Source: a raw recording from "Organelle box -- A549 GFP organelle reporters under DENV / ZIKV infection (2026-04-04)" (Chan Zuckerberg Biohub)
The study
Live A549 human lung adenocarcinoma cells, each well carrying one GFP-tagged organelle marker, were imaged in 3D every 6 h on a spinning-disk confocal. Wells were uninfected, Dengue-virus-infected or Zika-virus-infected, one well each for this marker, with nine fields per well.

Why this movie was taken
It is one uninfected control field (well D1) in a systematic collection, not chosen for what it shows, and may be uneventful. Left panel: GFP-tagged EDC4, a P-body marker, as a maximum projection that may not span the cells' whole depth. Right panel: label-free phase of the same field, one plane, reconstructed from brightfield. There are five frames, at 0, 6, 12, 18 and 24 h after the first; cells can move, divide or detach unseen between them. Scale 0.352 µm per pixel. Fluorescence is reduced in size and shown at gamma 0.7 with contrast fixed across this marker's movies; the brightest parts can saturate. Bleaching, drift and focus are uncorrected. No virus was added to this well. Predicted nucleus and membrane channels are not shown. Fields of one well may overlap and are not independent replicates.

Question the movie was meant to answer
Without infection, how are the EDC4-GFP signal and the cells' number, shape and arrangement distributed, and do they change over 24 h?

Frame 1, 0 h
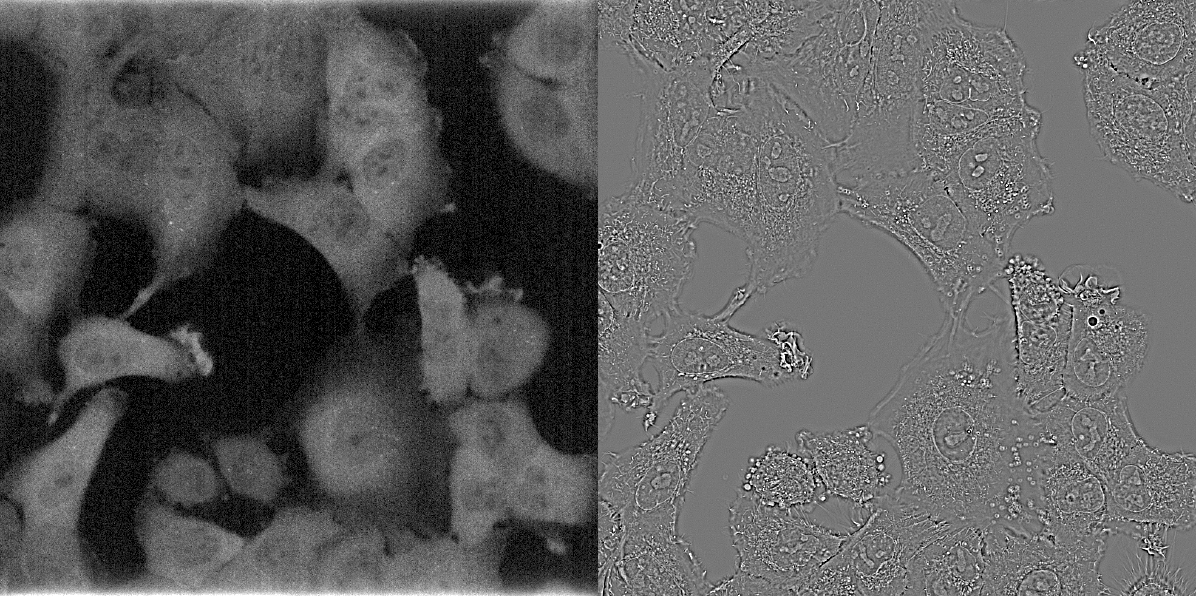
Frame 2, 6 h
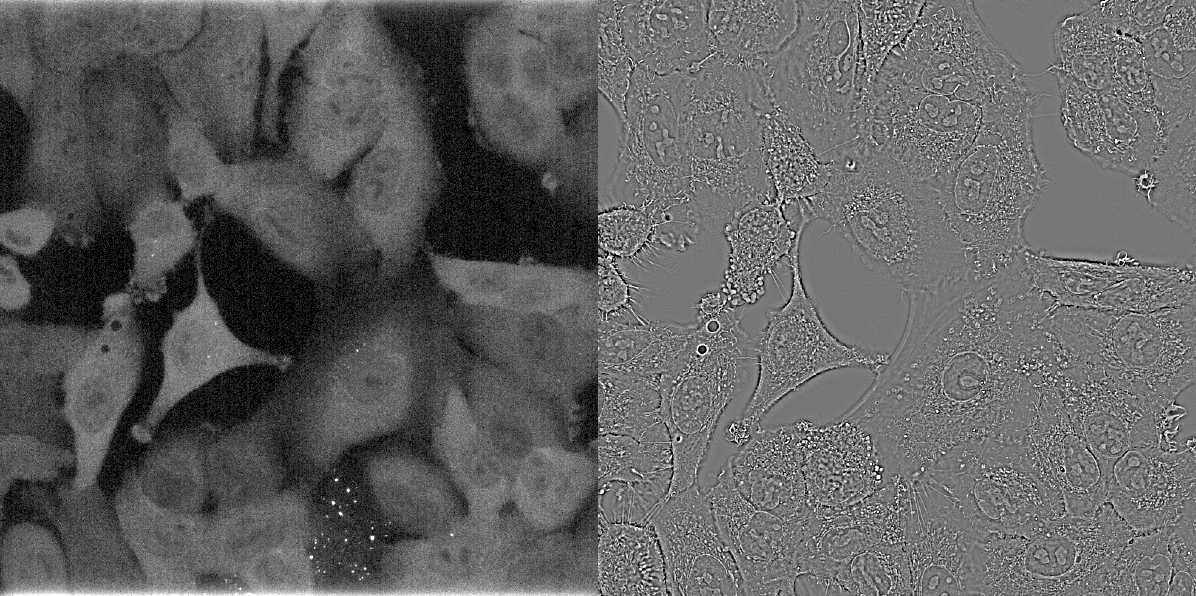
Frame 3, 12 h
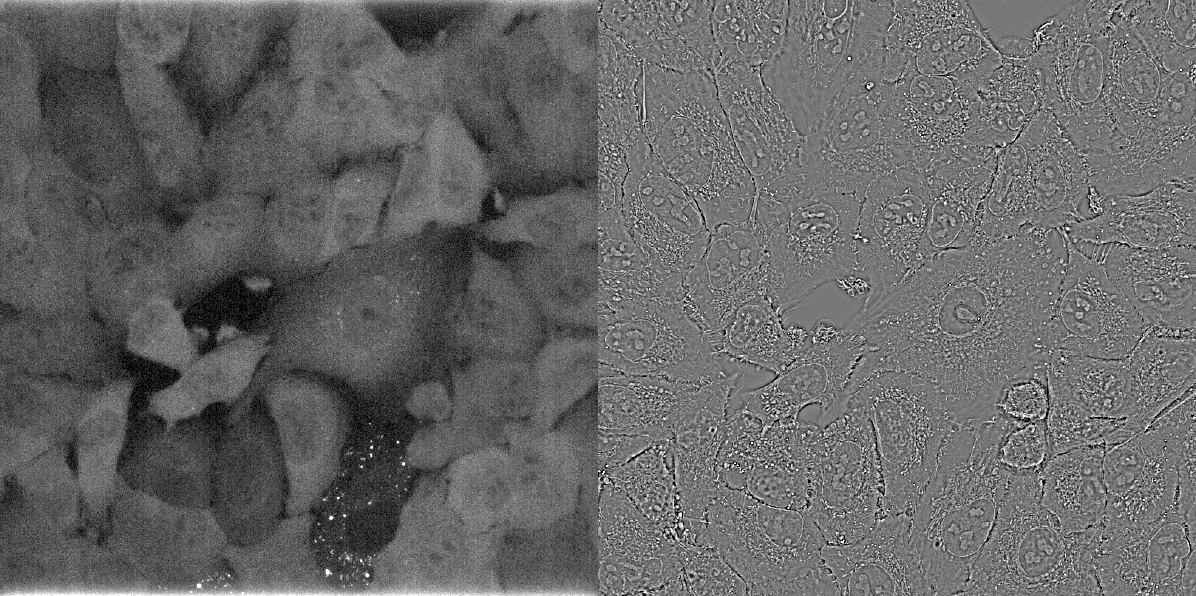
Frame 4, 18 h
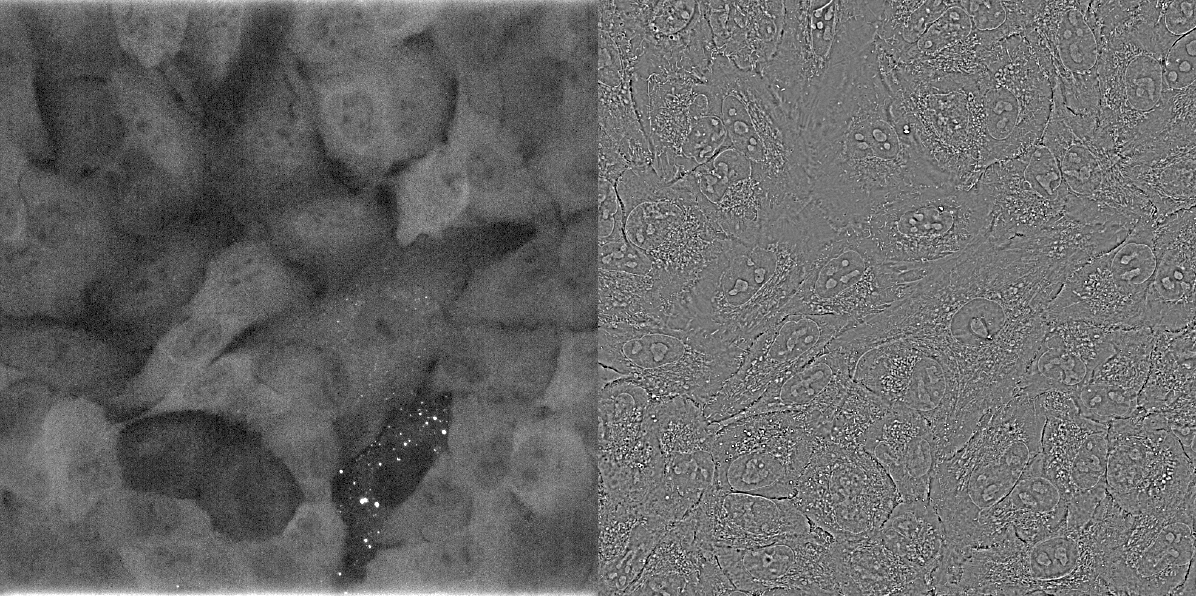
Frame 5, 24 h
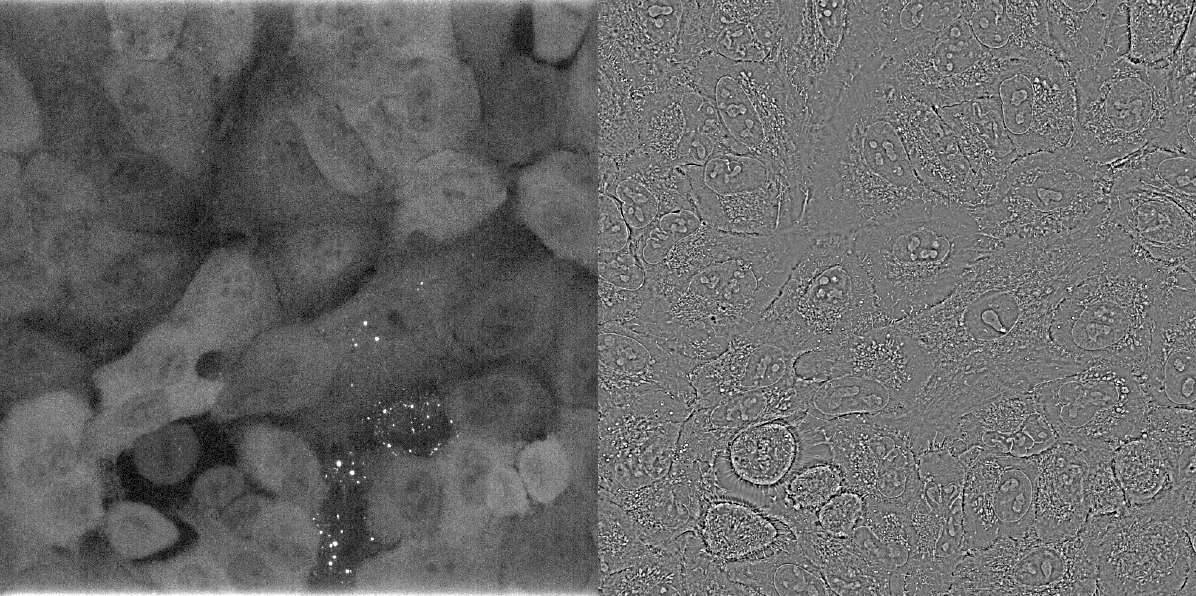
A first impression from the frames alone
A haze-poor, bright-punctate state persists and appears in both probable daughters. Seen: from 6 h one region, clearly a nucleated cell by 12 h, has well under half its neighbours' EDC4-GFP haze and many bright puncta. Neighbours keep normal haze. At 24 h two separate haze-poor bodies are present, each with puncta and apparently its own nucleus. Inference: the state is stable and passed through division. The simplest cause is loss or silencing of the tag plus autofluorescent vesicles such as lysosomes. The alternative is that most EDC4 has condensed, depleting the dispersed pool. The division itself was not caught, and a second haze-poor cell from below the field could account for one body.

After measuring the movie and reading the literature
Rare spotted cells, usually dimmer, seem inherited
In an uninfected culture carrying a green marker for RNA-processing granules, a few cells have many more bright spots and usually less green haze than their neighbours, and in two or three probable divisions both offspring kept the spots, most simply because these cells carry a different or altered marker.

What could not be tested comes first: no division was filmed, and the puncta were not identified. Claims of inheritance rest on frames 6 h apart, and the cause is inferred.

The main-movie cell is real. In all four frames from 6 h its haze is 0.44-0.59 of other cells and its puncta are 16-22 per 1000 µm², against 0.3-0.7 elsewhere. Its puncta pasted into other cells were recovered in at least 22 of 24 cases at each of five sites, so masking does not explain the neighbours.

A blind search for dense puncta found such cells in 3 of 4 uninfected fields, all one well. Hits in DENV_8 and ZIKV_4 were in cells of normal or high haze, so that spotting is different; sparse puncta also occur in ordinary cells.

Three before/after pairs look like divisions. In field 3, one nucleus at 18 h becomes two with a boundary at 24 h. In field 6, one cell at 12 h becomes two rounded, apparently bridged bodies at 18 h. In the main movie one large nucleus becomes two small crumpled ones, but another punctate body at the bottom edge earlier could be an incomer. Puncta appear in both products in 3 of 3. Low haze is less secure: it holds by the masked measure in main and field 3 (0.59, 0.58), but the two field 6 bodies reach 1.08 and 1.27 of the field at 18 h, perhaps because rounded cells are thicker. I therefore keep 'punctate state inherited, probably' and not 'haze-poor state inherited'.

Tag loss with exposed autofluorescence is weakened: dim non-punctate cells in the same movie show 0 puncta in 2.81 thousand µm². This is one pair, somewhat less dim, so the rival stays. Condensation is weakened: puncta hold 5.5-9% of the missing signal in 7 of 7 cell-frames, roughly, given the projection.

Stable reporter heterogeneity is the simplest reading: a stray cell of another organelle line, or a differently localised tag. Nucleus/cytoplasm ratio and phase texture did not decide, and the record is silent on the line.

The nearest paper opened reports that P-bodies dissolve and reform at division without memory of number (PMC3534667). What is left is a rare punctate class in this culture, a new example of mixed reporter populations (PMC11037917). Practical point: score puncta per cell here. Staining for EDC4, DCP1A and LAMP1 and genotyping the tag would settle it.

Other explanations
1. Tag lost or silenced, with autofluorescent lysosomes (the first reader's simplest cause): about 22%. Against: the main movie's dim non-punctate cells, haze 0.66, 0.66 and 0.72 of field, have 0 puncta in 2.81 thousand µm² summed over three frames, where the punctate cell's density predicts more than 40; and puncta would show through normal haze. So low haze alone does not reveal puncta. It remains open because those controls are one pair, less dim than the punctate cell at 12 h, and a lineage could also have unusual vesicles.

2. EDC4 condensed from the dispersed pool: about 10%. Against: puncta carry 5.5-9% of the missing haze in 7 of 7 cell-frames, a rough test on a projection with some saturated pixels. Total EDC4 could be lower as well. P-bodies dissolve at mitosis and their number is reported not to be remembered.

3. Artefact of display, noise or projection as the whole effect: about 3%. The classes move with nucleated cells and repeat in 3 fields; but see projection caveats.

Separate question, main movie only: one 24 h body is an incomer, about 35%.

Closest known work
Nearest opened: PMC3534667. Live GFP-Dcp1a in U2OS: P-bodies dissolve before mitosis and reform in daughters, with no correlation of number. Same: punctate P-body marker across division. Left as new: a rare, mostly haze-poor, highly punctate class whose puncta appear in both probable daughters, in an EDC4-GFP A549 culture.
PMC11037917 (opened): randomly integrated split-tag fragment gives heterogeneous, silenceable populations. Same kind of cause; no such punctate minority in the passages read.
PMC9987799 (opened): EDC4 scaffold and partners by transfection; no heritable classes in passages read.
PMC10964699 (opened): unwanted integration during knock-in; no EDC4 in passages read.
Abstract or opening only: PMC12346671, false-positive random integrants; PMC13307960, heritable expression states.

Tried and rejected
Nucleus/cytoplasm ratio to separate free tag from cytoplasmic fusion: overlapping. Phase texture to identify lysosomes: inconsistent. Field overlap: pairs scored 5.3-14.1 against 48.6 for a positive control, offsets disagreeing between frames. One 'blank' ROI (main 12 h, 22.9) lay on a cell and was discarded.

Projection and processing: a maximum projection that may not span the cell can exaggerate puncta over haze, hide puncta outside its range (focus rises in uninfected_0), and make thick rounded cells look hazier. It is not expected to produce cell-shaped differences that persist beside normal neighbours in the same frame, but it limits all absolute ratios and the condensation budget.

The rest-of-field punctum density in field 3 at 0 h is 2.80, inflated at least partly by a blebbing cell.

